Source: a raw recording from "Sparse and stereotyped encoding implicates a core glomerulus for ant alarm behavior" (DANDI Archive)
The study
The authors image odour-evoked calcium signals in the antennal lobe, the first smell centre of the brain, of living clonal raider ants (Ooceraea biroi). They ask how alarm pheromones are represented across glomeruli, and how alike this is between individuals.

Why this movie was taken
It is one of many recordings, each with one odour (alarm pheromone, general odorant or paraffin oil control), from the unilateral alarm pheromone set; it was not chosen for what it shows and may be uneventful. The worker, 98-104 days into adulthood, expresses GCaMP6s in olfactory sensory neurons, whose axons end in glomeruli; brightness rises with calcium. The alarm pheromone 4-methyl-3-hexanol (12%) is given from 2.3 to 7.3 s. Right antennal lobe; up lateral, right anterior, though the picture may be rotated or mirrored. Left: fluorescence. Right: rise over the first two volumes, black 0% or less to white +150%; falls are not shown. Maximum projection of 8 of 33 planes (35-140 µm deep, 15 µm apart), so depth is lost. 40 volumes, about 1.2 s apart, 0-47.18 s; 0.385 µm per pixel. Sideways movement was corrected plane by plane; bleaching and depth drift were not. Movement or drift can cause speckle, patches or bright edges at right.

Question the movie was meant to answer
Does fluorescence in the antennal lobe change around the odour pulse, and if so where, when and for how long?

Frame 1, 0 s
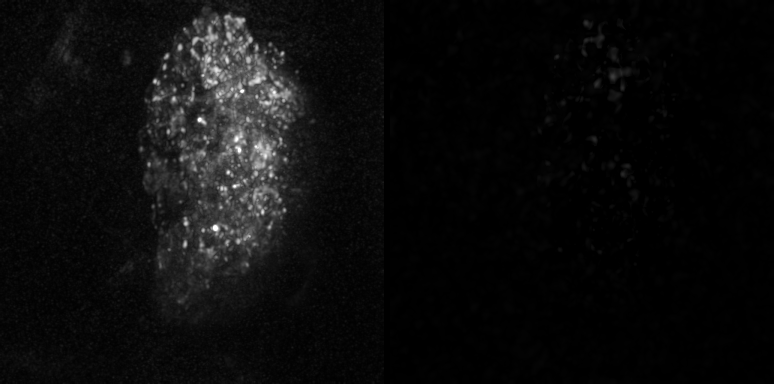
The right antennal lobe of this ant is at rest before the odour arrives, its sensory axons holding only baseline calcium. Olfactory sensory neurons in the antenna send these axons into glomeruli, and in insects generally, axons sharing a receptor type converge on the same glomerulus; clonal raider ants have roughly 500. When an odorant opens receptor channels, spikes travel to the axon terminals, voltage-gated calcium channels open, and transmitter is released onto projection neurons and local interneurons. GCaMP6s in the sensory neurons reports that presynaptic calcium, so this is the lobe's input rather than its output.

The pulse of 4-methyl-3-hexanol will test whether an alarm signal recruits a few dedicated glomeruli or many.

Resting GCaMP6s outlines the elongated lobe as packed, mottled neuropil, brightest laterally and fading medially, with some ring-like outlines that are probably glomerular rims. The intense small puncta may be swollen axon terminals, indicator aggregates or autofluorescent granules; one volume cannot separate them. The rise map is nearly empty, with faint scattered specks. Because this volume forms half of its own baseline, those specks reflect small differences between the first two volumes, from noise, slight movement or perhaps spontaneous firing, and not an odour response.

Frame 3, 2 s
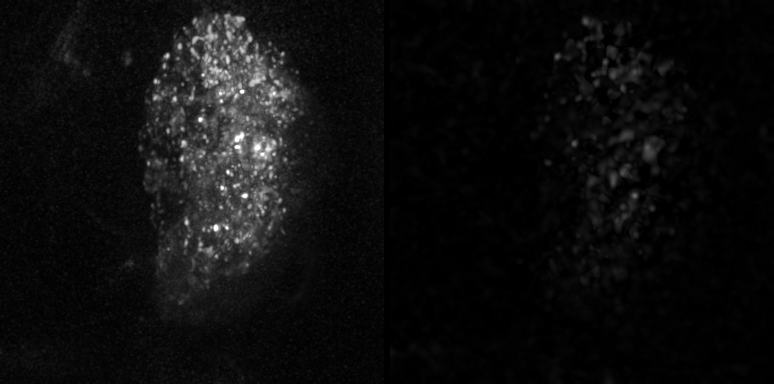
The lobe shows no convincing odour input yet. This volume begins at about 2.4 s, just after the nominal odour onset, so any odour-driven calcium would be caught only in its earliest phase, while odorant is still reaching the antenna and GCaMP6s is still brightening.

Weak rises now appear across much of the lobe, where the previous volume showed almost none. The pattern of bright puncta changes more between these two volumes than between the two before them, and the rises spread over sites with no common glomerular shape, which fits the tissue settling to a slightly different depth better than simultaneous firing of many receptor classes. This is also the first volume outside its own baseline, so more speckle is expected.

The clearest rise is a compact patch on the anterior side, about midway between the lateral and medial ends and roughly 10-15 µm across, so plausibly one glomerulus. It lies where the axons already shine brightest at rest, so a small depth shift alone could brighten it. A real response should strengthen and keep its glomerular shape during the pulse; a shift should not.

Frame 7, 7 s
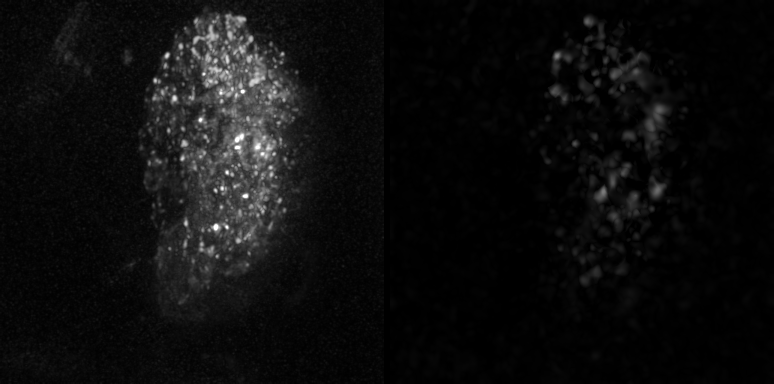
A restricted set of anterior glomeruli is probably beginning to receive odour input just as the nominal pulse ends. At 7 s two rises appear along the anterior side, an elongated one lateral to the patch seen at 2 s and a compact one medial to it. Neither stood out a volume earlier, and raw fluorescence brightens at both. The fine pattern of the rest of the lobe stays much the same between these volumes, so a whole-lobe shift is a poor explanation. The volume starts at about 7.3 s, 5 s after the nominal onset, so slow odour arrival is likely; an offset response cannot yet be excluded. Smooth growth and decay in fixed positions would confirm calcium entry.

Until then, the lobe showed no broad, synchronous recruitment. The anterior patch I favoured at 2 s faded instead of strengthening, which argues against an odour response there.

A small glomerulus-sized patch in the middle of the lobe jumped within one volume at 4 s and stayed flat through 7 s. Sustained presynaptic calcium could do this, but so could a lasting depth shift, and the spots brightening along the posterolateral edge also fit movement.

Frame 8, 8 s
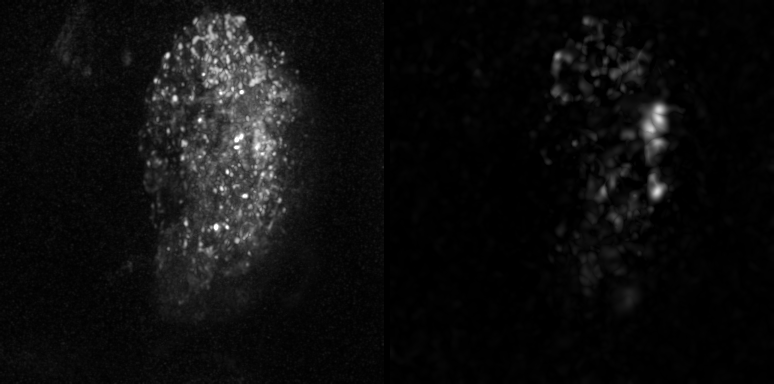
A small group of neighbouring anterior glomeruli now receives strong sensory input, the first change here that looks convincingly like an odour response. The anterior rises seen at 7 s keep their places and brighten sharply within one volume, while the speckle elsewhere stays similar or weakens, so movement of the whole lobe is a poor explanation. The elongated rise I described as one structure now resolves into about four compact patches separated by dark seams, probably glomerular borders, with a separate patch medial to them. Their axon terminals are probably firing together, letting in calcium and releasing transmitter onto a restricted set of projection neurons and local interneurons.

This volume begins about 1.2 s after the nominal pulse end. Slow odour delivery and clearance plus GCaMP6s kinetics could explain the delay; an offset response remains possible.

The mid-lobe patch has dimmed, weakening its case as sustained input. A faint, diffuse patch near the medial end is new and unproven.

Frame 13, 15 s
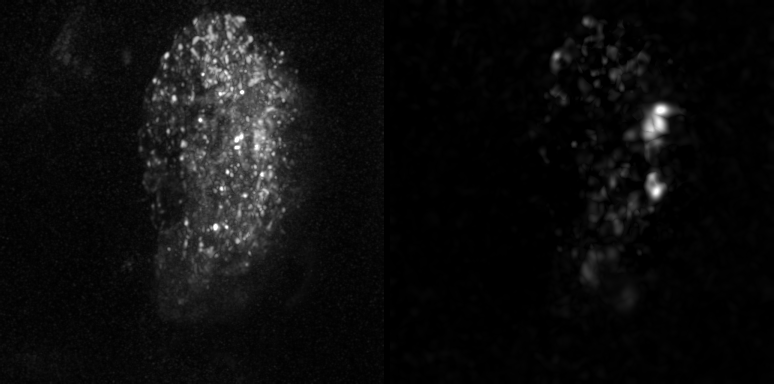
The anterior glomeruli reached their strongest sensory input after the nominal pulse and are now slowly losing it, which supports an odour response. They brighten further until about 10-12 s, visibly in raw fluorescence too, with rises in places beyond the +150% that the map can show, then dim gradually while keeping their positions and dark seams. A depth shift would not easily confine this rise and fall to one cluster.

The glomeruli do not share one time course. Within the lateral group, a central patch is brightest near 10 s, while its lateral neighbour brightens by 11 s and is still strong at 15 s. The group's most medial patch has faded most, and the separate medial patch stays bright. Different receptor sensitivities, adaptation or presynaptic inhibition could cause these differences.

Calcium remains raised more than 7 s after the nominal pulse end. GCaMP6s decay alone probably cannot explain this, since in mouse sensory neurons its signal falls with a time constant near 0.7 s (PMC5898788); lingering odorant, continued firing or slow calcium clearance could. Near the medial end, faint diffuse patches rise and begin to fade on nearly the same schedule, so they are probably weak odour input too.

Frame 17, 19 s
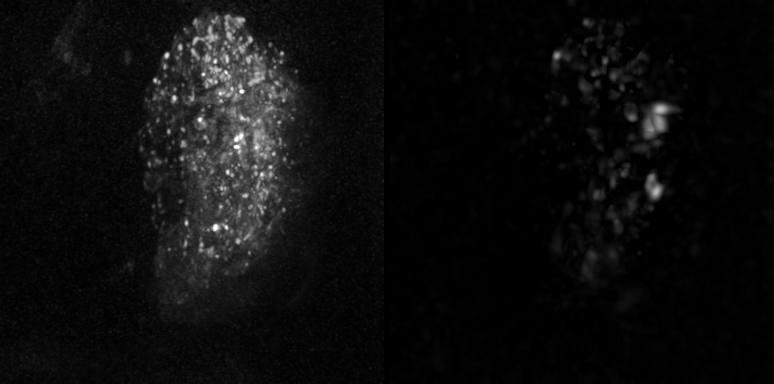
The responding anterior glomeruli keep losing presynaptic calcium, gradually and roughly together, as expected when receptor drive wanes and terminals pump calcium out. From 15 to 19 s, the main lateral patches and the separate medial patch drop from rises of about 95-115% to about 60-75% without moving. Much of the lateral speckle barely changes, so bleaching alone is a poor explanation; that speckle more likely reflects a lasting shift than odour input.

Calcium remains clearly raised about 12 s after the nominal pulse end. The shared slow decline hints at a common cause, perhaps odorant lingering around the antenna, though prolonged firing or slow clearance in the terminals could contribute.

At 19 s a small ring-like patch appears just posterior to the lateral group, while a faint patch beside the group disappears. The same exchange happened for a single volume near 10 s, which suggests a slight local depth shift rather than a newly recruited glomerulus. The diffuse medial patches weaken alongside the anterior glomeruli, as a weak part of the same odour response should.

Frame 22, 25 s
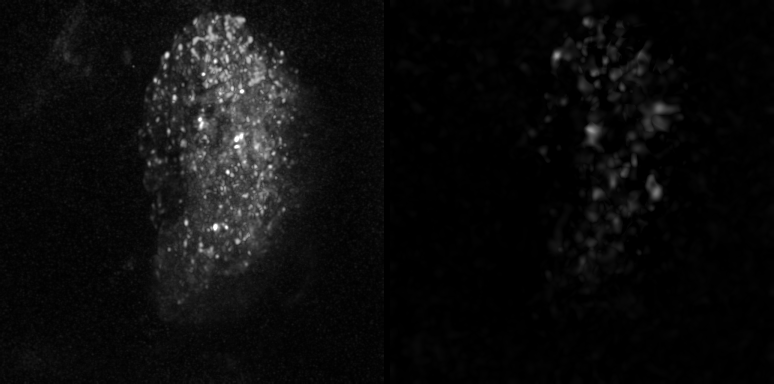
The anterior glomeruli continue to lose presynaptic calcium, while one mid-lobe site gains and then begins to lose it on its own schedule. The lateral group's main patches keep only about a fifth to a third of their peak rise by 25 s, about 18 s after the nominal pulse end. The separate medial patch fades less than the centre of the group and is now about as bright, so the shared decline I described at 19 s is only approximate.

Posterior to the lateral group, a glomerulus-sized patch emerges at 21 s, peaks near 23 s and is dimming by 25 s; raw fluorescence there rises by more than half. Most speckle elsewhere barely changes, so a whole-lobe depth shift explains it poorly, although local movement of its bright puncta could contribute. Because it rises while the responding glomeruli fall, odorant simply lingering is an unlikely cause. Spontaneous firing in one receptor class or release from presynaptic inhibition is possible, and one trial cannot tie it to the odour.

The ring-like patch from 19 s fades within a few volumes, so it remains unconvincing as recruitment.

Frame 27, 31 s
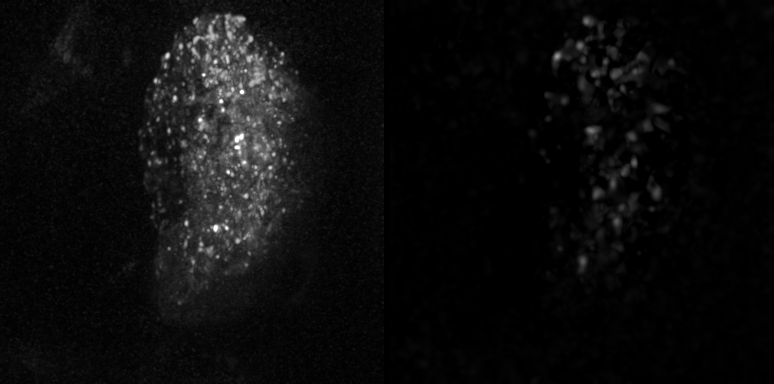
The odour-linked calcium in the anterior glomeruli has nearly drained away, about 24 s after the nominal pulse end, as their sensory terminals approach baseline. The lateral group shrinks to faint fragments barely above the surrounding speckle. The separate medial patch also fades but keeps its shape, so it remains the easier of the two to recognise.

This late decline is not smooth: the lateral group dips at 29 s, partly recovers at 30 s and dips again at 31 s. The mid-lobe patch, also fading overall, flickers at the same times, while the speckle stays level. A small shared depth jitter probably explains these flickers better than renewed firing. The lobe's fine pattern stays steady throughout, however, so jitter does not readily account for the mid-lobe patch's slower rise and fall since 21 s, which remains plausible as local calcium.

A compact spot near the medial end brightens at about 27 s and then holds a plateau, so it could be sustained local input or a bright punctum displaced in depth. The posterolateral edge spot barely changes, consistent with a lasting displacement rather than decaying odour input.

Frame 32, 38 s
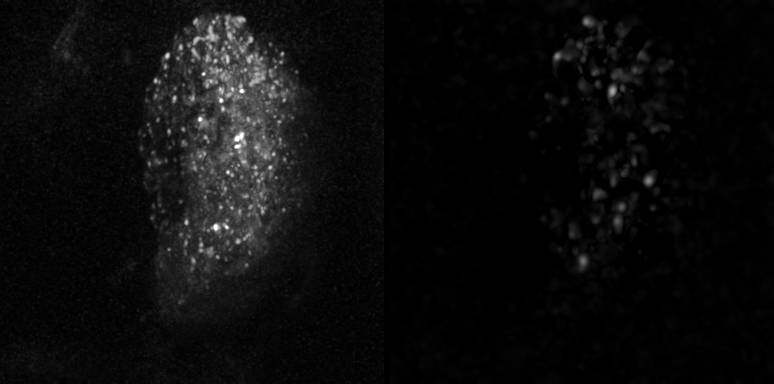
The anterior glomeruli have now lost almost all of their odour-linked calcium, about 30 s after the nominal pulse end, so their sensory input is close to its pre-odour level. The lateral group leaves only faint fragments among the speckle. The separate medial patch, still recognisable at 33 s, thins through 36 s. The mid-lobe patch also fades unevenly and is barely visible by 38 s, so whatever caused it was temporary.

The anterior area that shone brightest at rest, between the lateral group and the medial patch, has meanwhile lost about two fifths of its raw fluorescence, while the lobe as a whole lost about an eighth. Falling resting calcium, local bleaching or depth drift could cause this, and the rise map hides it.

At 38 s, two compact rises appear within one volume: one in the lateral half of the lobe, the other at the lateral edge of the fading medial patch. The lobe shifts slightly near 36 s but hardly between 36 and 38 s, so local movement and local firing both remain possible. The rises come too late and too suddenly to continue the odour response.

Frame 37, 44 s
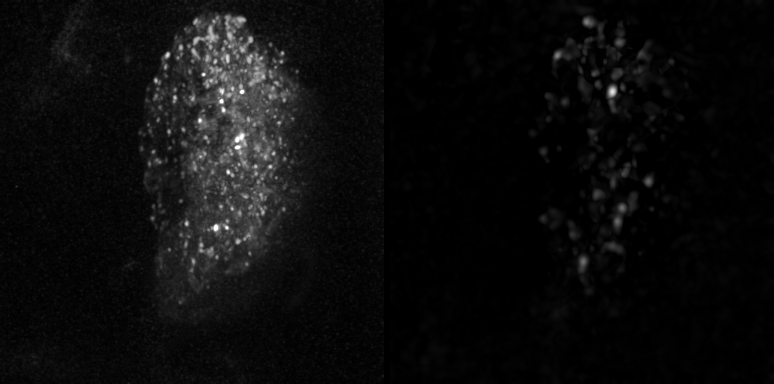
The lobe's odour response is now essentially over, more than 36 s after the nominal pulse end: the lateral group of anterior glomeruli keeps a faint curved fragment until about 40 s, then merges with the speckle. Their sensory terminals have probably returned close to resting calcium.

The two compact rises from 38 s both persist, but neither follows the smooth rise and decay of the earlier response. The lateral one softens and stretches at 39-40 s, jumps brighter at 41 s as the glomerular fragment disappears, then stays bright. Its puncta brighten in place rather than moving sideways, so either sustained calcium in a few axon terminals or a lasting change in their depth could explain it. The one beside the former medial patch dims gradually, losing about a third of its rise by 44 s.

Toward the medial end, a small curved patch emerges at 39-40 s and weakens by 44 s. Brief spontaneous input or slight movement could explain it; its late onset argues against direct odour drive.

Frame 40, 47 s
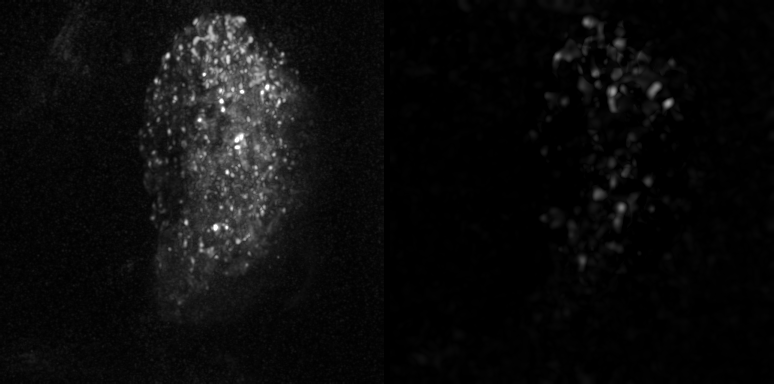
A small anterolateral part of the lobe may be gaining sensory input again as the movie ends, nearly 40 s after the nominal pulse. Two patches, absent at 45 s, appear at 46 s and brighten at 47 s. In raw fluorescence they are puncta on opposite sides of a small ring with a darker centre, roughly 8-10 µm across, and they nearly double in brightness, so they probably mark the rim of one glomerulus rather than two neighbours. They lie in or near the territory of the lateral glomerular group, so renewed firing of those axons, or of another receptor class beside them, is possible. The growth over two volumes and the ring-like shape fit calcium entry, but the persistent lateral punctum dims at the same time, so local depth movement could explain both. No decay is recorded to decide between them, and the delay makes direct odour drive unlikely.

The curved patch near the medial end continues to fade, so it was at most brief input.

Overall, the best-supported odour response remains the few anterior glomeruli that rose around pulse end, peaked near 10-12 s and declined over about 30 s. One trial without its control cannot establish odour specificity.

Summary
Olfactory sensory neurons carry odour information from the antenna to glomeruli, where calcium entering their axon terminals triggers transmitter release onto projection neurons and local interneurons. GCaMP6s here reports that presynaptic input. The lobe began at rest. From 2 s weak, scattered rises appeared, which mostly reflect a small, lasting depth shift early in the recording. At 7-8 s, a few neighbouring anterior glomeruli gained calcium: a lateral group of about four patches and one separate medial patch. They peaked near 10-12 s, in places beyond the +150% the map can show, and were still clearly raised at 19 s. Faint diffuse patches near the medial end rose and fell on nearly the same schedule and were probably weak input too. The lateral group was dim by 25 s, and all had nearly returned to baseline by 31-38 s. Lingering odorant, continued firing or slow calcium clearance could explain the long decline. A mid-lobe patch peaked separately near 23 s. Later compact rises at 38-47 s are unexplained. The area brightest at rest lost about two fifths of its fluorescence over the movie, more than the lobe as a whole.

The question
Yes: fluorescence rises around the end of the odour pulse, in a restricted anterior set of roughly five glomerulus-sized patches, with weak rises near the medial end, rather than across the lobe. The rise appears at 7-8 s, peaks at 10-12 s and fades over about 20-30 s. The 0 s frame lacks it, 8 s shows it strongly, 19 s shows the patches dimmer but in place, and by 38 s they are essentially gone. A second recording of this ant with the same odour shows the same sites rising at the same time, and two other workers given it also respond at 7-8 s in a few sites. This ant's 4-methyl-3-heptanol recording shows no such rise at these sites. The response is therefore repeatable and probably odour-driven, but no paraffin oil control was compared, actual odour arrival is unknown, only 8 of 33 planes are shown, falls are hidden, and depth drift obscures weak responses. The slow dimming of the brightest resting area also occurs in this ant's recording with the other odour and begins early, so it cannot be credited to this odour.

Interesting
1. The anterior input starts about 5 s after nominal onset, peaks 3-5 s after the nominal pulse end and outlasts it by over 20 s. An alarm signal could persist in the lobe, or odorant could arrive late and linger. In a closely related study the odour air was redirected 3 s after the trigger (PMC11265976); whether the nominal times already count such a delay is unknown. In flies, strong odour pulses make sensory neurons fire on after the pulse (PMC4994068). I am confident of the timing, not its cause. Measure odorant at the antenna with a photoionization detector while recording sensory neuron spikes, and compare a non-alarm odorant.

2. Neighbouring glomeruli follow different time courses: one lateral patch brightens later than its neighbour, the group's most medial patch fades first, and the separate medial patch fades more slowly than the group's centre. Receptor sensitivity, adaptation or presynaptic inhibition could cause this. I am moderately sure. Repeat trials over a concentration series, then block GABA receptors.

3. Other sites rise off schedule: the mid-lobe patch at 21-25 s and a ring-like site beside the lateral group's territory at 46-47 s. This ant's repeat recording also has a late mid-lobe rise, but at another site and time. Spontaneous firing or release from inhibition is possible, but I have low confidence because local depth movement could mimic both. Image long odour-free periods with a calcium-insensitive red marker in the same axons.

